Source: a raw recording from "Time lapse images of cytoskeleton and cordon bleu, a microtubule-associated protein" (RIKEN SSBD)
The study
The authors ask how microtubules affect condensate formation and actin assembly by the actin nucleator Cobl (cordon-bleu) at epithelial junctions, using cell recordings and cell-free assays with purified proteins.

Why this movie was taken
It is the actin plus Cobl condition, without microtubules, in a set that also includes actin alone and actin with Cobl and taxol-stabilized microtubules. There are no cells. Rabbit skeletal muscle actin (1 µM, 20% Alexa Fluor 488-labelled; grey) was mixed as monomers into polymerization buffer with 100 nM purified FLAG-tagged full-length mouse Cobl. Only actin is imaged; Cobl is not visible. Single-panel TIRF shows only actin near the glass, which is coated with inactivated (NEM) myosin to tether filaments; the buffer contains 0.5% methylcellulose. Room temperature; 91 frames, 10 s apart, 0 to 15 min; 0.16 µm per pixel, field 82 µm. The delay from mixing to the first frame is unknown. Images are lightly smoothed with one fixed contrast for this movie (gamma 0.85), without bleach or drift correction; brightness cannot be compared between movies.

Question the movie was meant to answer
How does actin assembly proceed over time, in filament number, length and arrangement, when Cobl is present without microtubules?

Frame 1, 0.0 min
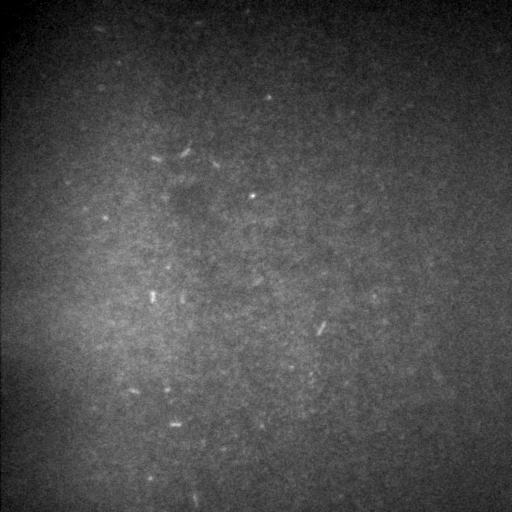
Purified actin is just leaving its nucleation phase: most of it still appears to be unassembled, and only a dozen or so short filaments, up to about 2.5 µm long, lie near the glass among some smaller spots. Labelled actin in solution probably contributes much of the diffuse haze, although uneven illumination shapes it too.

Actin monomers rarely form a stable nucleus unaided, because dimers and trimers fall apart quickly. Once a nucleus exists, subunits add mainly at its barbed end; from published rate constants for filaments tethered by inactivated myosin, 1 µM actin should lengthen a filament by roughly 1.5 µm per minute (PMC4375888), so these are probably only a few minutes old. Cobl carries three actin-binding WH2 domains that act together in nucleation (PMC4559358). Here it is unlabelled, so a bright spot could be a very short filament, an actin cluster with or without Cobl, or an aggregate.

Inactivated myosin tethers filaments and methylcellulose holds them close to the surface, where TIRF can see them. The filaments are scattered and point in different directions, with no obvious bundles or shared origin. The two actin-alone recordings begin with almost no filaments, but so do the other two Cobl recordings, so this early start may partly reflect a longer wait after mixing.

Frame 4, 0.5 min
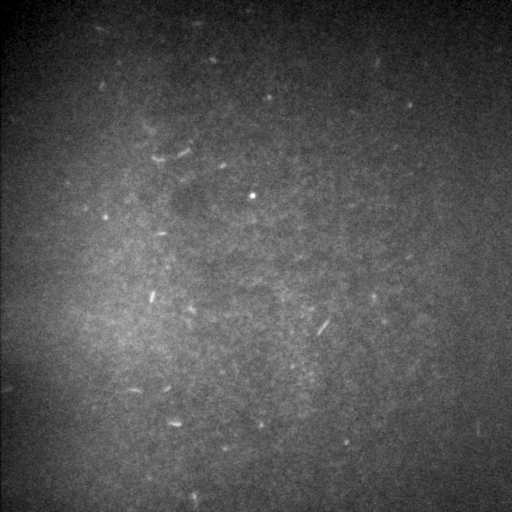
Existing actin filaments are slowly elongating, while a few more appear at the surface. The clearest case, a straight filament right of centre, lengthens from about 2.6 to 3.1 µm. One end stays nearly fixed while the other advances, as expected if monomers add mainly at the barbed end, although polarity is not marked. Its rate of roughly 1 µm per minute is, if anything, below the 1.5 expected for unaided growth at 1 µM actin (PMC4375888), so this filament gives no sign that Cobl speeds elongation. Others gain little, and the bright upright one mostly pivots; blur hides small gains.

New arrivals are not necessarily new nuclei. One filament left of centre appears within 10 s already about 1.5 µm long, too fast for growth from a nucleus, so it probably formed in solution and was captured by the myosin. Several short filaments still turn or shift, suggesting loose tethering. The brightest spot intensifies slightly but sends out no filament, leaving its identity open.

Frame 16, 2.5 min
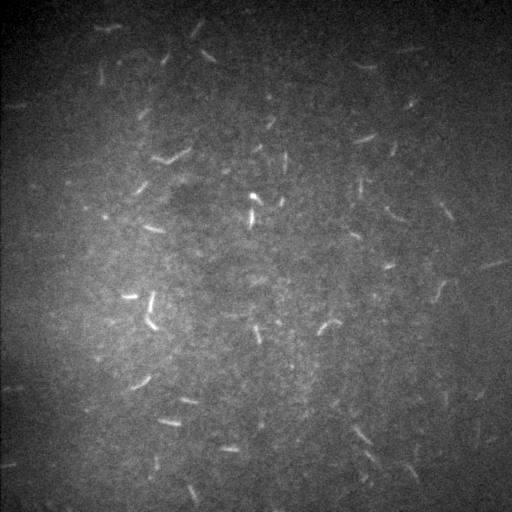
Actin assembly is now adding filaments as well as lengthening them: roughly 40 to 50 lie near the glass, about three times as many as before, most 2–5 µm long. The right-of-centre filament keeps one end nearly fixed while its other end extends along a curve, reaching about 5 µm, or about 1 µm per minute. Other clear ends typically advance about 0.8–0.9 µm per minute, slower than the roughly 1.5 expected for unaided 1 µM actin (PMC4375888) and than the 0.9–1.4 seen this early without Cobl in at least one of two recordings, so faster elongation does not explain the build-up.

Several newcomers, including one just below the brightest spot, arrive already micrometres long. Continued nucleation in solution followed by surface capture probably feeds the rising count; Cobl could contribute, but its effect cannot be isolated here.

The brightest spot, previously without a filament, gains a swinging process from about 1.2 min, now nearly 2 µm long. It may be a nucleation site, or a clump holding one filament end.

Two V shapes form where separate filaments' ends meet, so they are not evidence of branching. Orientations remain mixed, without clear bundles.

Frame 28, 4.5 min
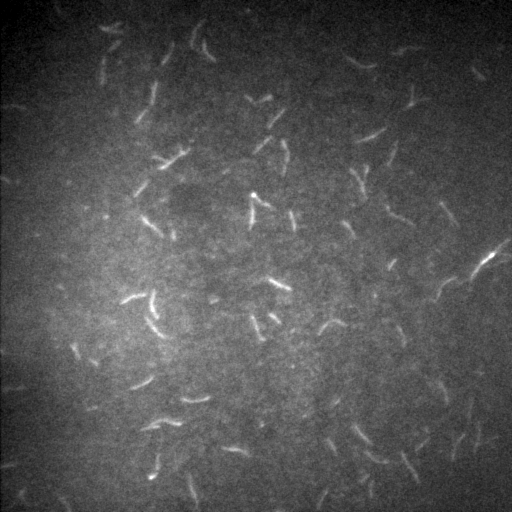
Actin assembly is still adding filaments, now about 60 to 70 near the glass, and a large actin assembly has landed among them. Near the right edge, a bundle-like structure at least 8 µm long, with a bright core and splayed ends, appears between 3.8 and 4.2 min where only a faint filament lay. That is far too abrupt for local growth, so it probably formed in solution and was captured. Cobl may have linked its filaments, but methylcellulose above about 0.2% bundles actin by itself (PMC2443286). By 4.5 min a thin strand from its lower end reaches a neighbouring filament. Near the centre, a single filament arrives already about 4 µm long.

Several well-followed filaments gain about 1.6–2 µm, or 0.8–1 µm per minute, so monomer supply has not obviously run down. The curved right-of-centre filament gains only about 0.7 µm and stops by about 3.7 min; its end may be blocked or may have left the TIRF layer.

The brightest spot's process nearly doubles to about 3.5 µm, its free end moving outward. The upright filament below now reaches the spot too, making a V from initially separate filaments rather than two shown nucleating there.

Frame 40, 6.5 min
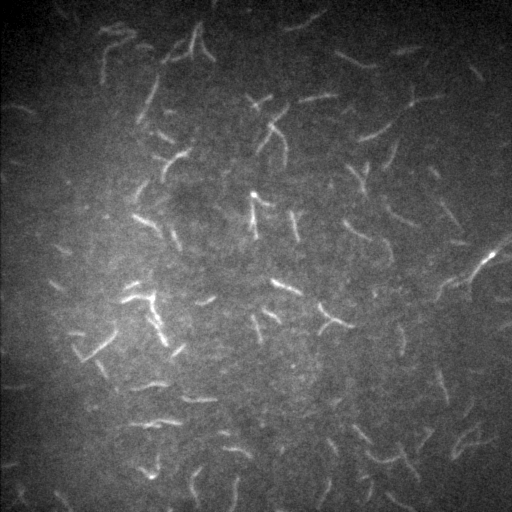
Actin is both elongating and still nucleating, and its filaments are now long enough to meet their neighbours. Roughly 80–90 lie near the glass, and clear ends still advance about 0.8 µm per minute, as before, so there is no sign of monomer shortage. Two filaments toward the top arrive within about 20 s already 6–7 µm long. Captured filaments are therefore longer than before, as expected if filaments in solution have been growing at a similar rate since early on. Others first appear only 1.5–2 µm long, suggesting newer nuclei, or fragments.

Left of centre, one filament grows down onto another and lies along it, making a brighter stretch. This could be mere overlap, crowding by methylcellulose or crosslinking by Cobl. A Y right of centre likewise forms when a newcomer meets an existing filament, so it is not branching.

The brightest spot's process stops lengthening at about 3.7 µm, and the spot adds no clear new one, weakening the idea of an active nucleation site. The captured bundle keeps its place, but strands fan out from its lower end, one lying beside the neighbouring filament and another extending downward; its filaments may still be growing, or free ends may be settling onto the glass. Orientations remain mixed.

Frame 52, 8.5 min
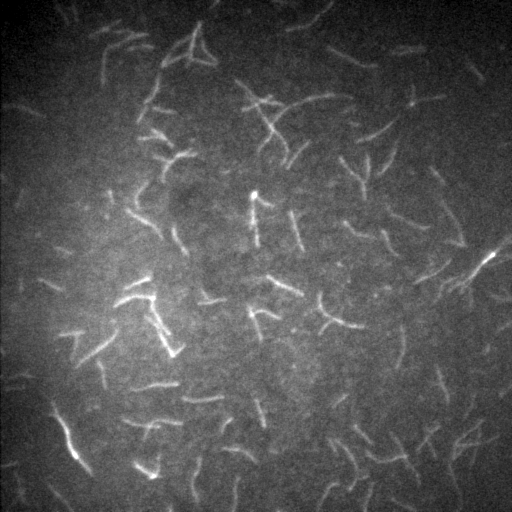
Actin is still elongating and being captured, and a second large assembly has joined the layer. At lower left, a bright cable about 10 µm long appears between 6.8 and 7.2 min where nothing resembling it lay, so it probably formed in solution. It later spans about 13 µm, by growth or by settling into the TIRF layer. Cobl crosslinking or methylcellulose crowding could explain it; a thick bundle also appears abruptly in an actin-alone recording, so Cobl is not required for such a structure.

About 100 filaments are now visible, and new ones arrive 5–6 µm long near the earlier bundle and above centre. Growing ends advance at the same pace as earlier, about 0.8 µm per minute with most between 0.7 and 0.95, so the movie gives no sign of monomer depletion. Some filaments have stopped altogether, such as a short one toward the lower right that stays near 4.5 µm; blocked ends, tethering or growth out of the TIRF layer could each do this.

Contacts are accumulating: below centre, two separate filaments meet in a V, and the bright left-of-centre filament reaches a short neighbour. The network is arising from encounters, without visible branching. The brightest spot adds no clear new filament.

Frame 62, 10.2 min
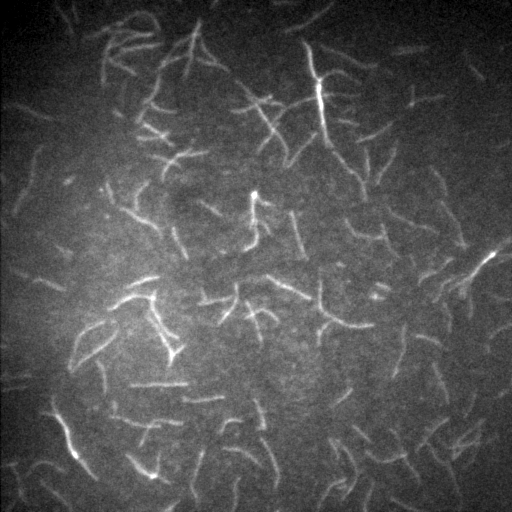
Actin assembly is still supplying longer filaments to a crowding surface layer, and a third cable has been captured. In the upper part of the field, a cable segment appears by 8.8 min and the assembly spans about 16 µm by 9.0 min, so it probably formed in solution and settled stepwise, perhaps as two pieces. The gap within it closes by 10.2 min, while an arm of a Y-shaped group below it extends upward to meet its lower end. The cable also lies across an arc-shaped filament already there, so part of its branched look is overlap. These contacts could join or merely overlap filaments; neither Cobl crosslinking nor methylcellulose crowding is excluded.

Roughly 110–120 filaments are visible. One newcomer is about 8 µm long near centre. At left, a piece arriving at 9.3 min becomes continuous with a short filament already there by 9.5 min, making a line of about 12 µm by capture and overlap or annealing. Clear ends keep advancing about 0.8 µm per minute, so monomer depletion is not evident.

The upright filament that touches the brightest spot lengthens by 1–2 µm at its far end, which curls; the spot's own side process stays short. Another filament appears late beside the upright one at mid-length, without evidence that it branched there.

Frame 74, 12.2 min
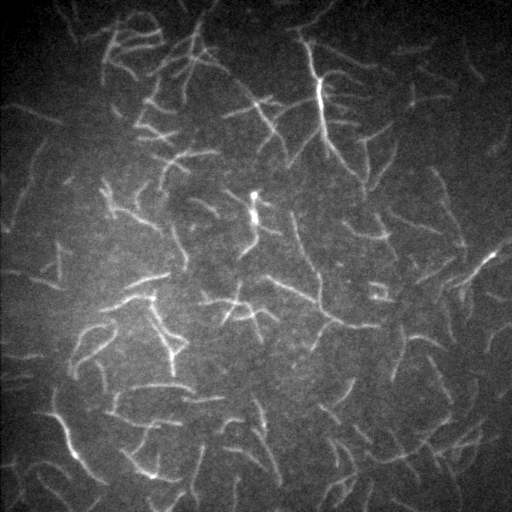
Actin growth now mainly ties the surface layer together: advancing ends reach neighbours faster than new filaments clearly add to the count, still roughly 120 and harder to judge as overlaps build. Right of the brightest spot, a filament advances at about 0.9 µm per minute and by 12.0–12.2 min meets the upper end of the branched-looking group below, which was itself extending toward it. Left of centre, another end reaches the arm of a Y and closes a small triangle. These junctions form by encounter and could be simple overlaps.

Other clear ends also advance about 0.8 µm per minute, unchanged from early in the recording, so monomer remains well above the barbed-end critical concentration.

The upright filament below the brightest spot thickens abruptly by 10.3 min as an oblique filament appears across it, which suggests capture and overlap, not new nucleation. The stretch stays bright, as crosslinking by Cobl or methylcellulose crowding might produce. No further large cable arrives, although several single filaments do, including one about 5–6 µm long at left.

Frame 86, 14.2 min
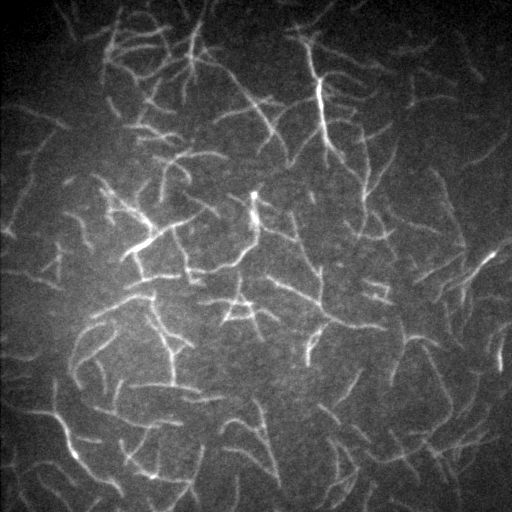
Actin assembly in solution is still delivering large structures: a fourth one settles left of centre, so the earlier lull in cable arrivals was temporary. A bright, straight piece lies over an existing filament there by 13.5 min and strengthens by 13.8 min, then a thick, oblique cable about 15 µm long joins it at 14.0 min. It may be one assembly landing in stages, or several landing together; Cobl crosslinking and methylcellulose crowding remain possible explanations.

The upright filament below the brightest spot reaches a left-hand neighbour between 13.0 and 13.3 min, its line lengthening by roughly 8 µm in 20 s. That is far too fast for monomer addition, so another filament was probably captured in the gap, overlapping or perhaps annealing end to end, or a hidden stretch of the same filament settled into view.

Slower contacts fit elongation: the stem of the small left-of-centre triangle gains over 1 µm to meet the filament below, and a small triangle below centre closes. Clear ends still advance about 0.8 µm per minute, so monomer depletion is not evident.

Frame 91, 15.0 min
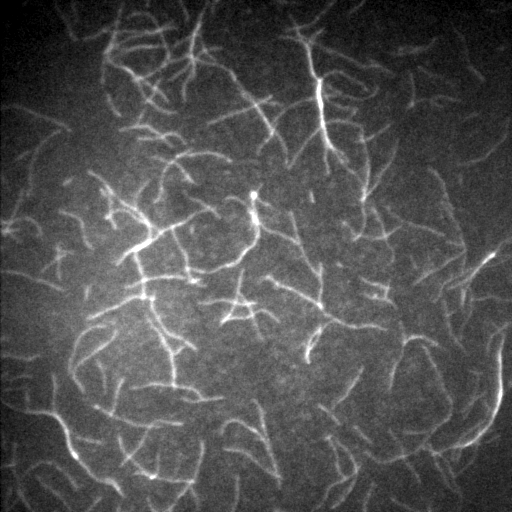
Actin structures preassembled in solution are still landing as the recording ends. Near the lower right edge, a bright piece about 6 µm long becomes a curved cable of roughly 20 µm or more within 10 s, then barely changes. Monomer addition is far too slow for this, so the rest of a bundle touching at one point probably settled into the TIRF layer. Its lower part lies along existing filaments; Cobl crosslinking or methylcellulose crowding could hold it together.

A single filament about 6 µm long also lands at upper left by 14.5 min. Left of centre, the short stem below the oblique cable extends by about 3 µm to the bent filament below within 10 s, too fast for elongation, suggesting capture of another filament.

The last frames still show filaments lengthening at about the earlier pace, so actin has not reached its assembly plateau. Over 15 min, scattered short filaments have become a mixed-orientation layer with several cables, built by nucleation, elongation and capture. Two actin-alone recordings also end as networks of overlapping filaments, one with a late thick bundle, so Cobl's likeliest share is the earlier appearance of filaments, not the final arrangement.

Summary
Purified actin monomers form nuclei slowly, then elongate mainly at their barbed ends; inactivated myosin captures filaments at the glass. At 0.0 min about a dozen filaments, up to 2.5 µm long, lie near the surface, rising to 40–50 by 2.5 min, about 100 by 8.5 min and roughly 120 by 12.2 min, when overlaps make counting uncertain. Growing ends advance at about 0.8 µm per minute from start to finish (0.85 before 4 min, 0.78 after 10 min), so monomer is not visibly depleted, although some filaments stop. Many filaments arrive already micrometres long, so assembly in solution feeds the surface. Thick assemblies also land, each too abruptly for local growth: near the right edge (3.8–4.2 min), lower left (6.8–7.2), upper part (8.8–9.0), left of centre (13.5–14.0) and lower right (14.2–14.3). Filament ends meet neighbours, building a mixed-orientation network by encounter, without demonstrated branching. Cobl probably contributes to early nucleation, but it is unseen.

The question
The movie answers the question partly. With Cobl and no microtubules, actin filaments increase about tenfold near the glass, many lengthen from under 2 µm to several micrometres, some beyond 10, and scattered filaments become an overlapping network with several cables but no common orientation (0.0, 2.5, 8.5, 12.2 and 15.0 min). Compared with two actin-alone recordings, filaments appear earlier: ten clearly detected ones are present by about 1–2 min in all three Cobl recordings but only by about 4–5 min without Cobl. This fits nucleation by Cobl, although the unknown delay after mixing could contribute. Elongation is not faster: ends grow at about 0.8 µm per minute here, 1.2 in the other two Cobl recordings and 1.1–1.4 in actin alone, against roughly 1.5 expected (PMC4375888). By 15 min the visible filament length here is no greater than in actin alone. The count mixes nucleation with capture. One recording with microtubules was denser, but it was not analysed far enough to settle their effect.

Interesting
1. Cables arrive preassembled, some with a bright core and splayed ends (8.5, 15.0 min). Abrupt capture is fairly certain. A thick bundle also lands without Cobl, and methylcellulose above about 0.2% bundles actin (PMC2443286), so Cobl crosslinking is a guess. Test: label Cobl, and vary Cobl and methylcellulose separately.

2. The brightest spot stays put for 15 min and gains a process from about 1.2 min, which stops near 3.7 µm by about 5 min; no clear further nucleation there is seen. An actin-alone recording has a similar lasting spot, so Cobl is not needed to make one. It could be a cluster holding a filament end, or an inert aggregate. Persistence is certain, identity unknown. Test: two-colour imaging of Cobl and actin, with a pulse of second-colour actin to find the growing end.

3. Growing ends keep a steady pace that is about a third slower than in the other recordings, whether or not these contain Cobl. A lower active monomer concentration in this preparation could explain both the slow pace and the modest final length, but so could denser tethering. Confidence is moderate for the difference, low for the cause. Test: repeat one actin batch with and without Cobl, and measure elongation against actin concentration.

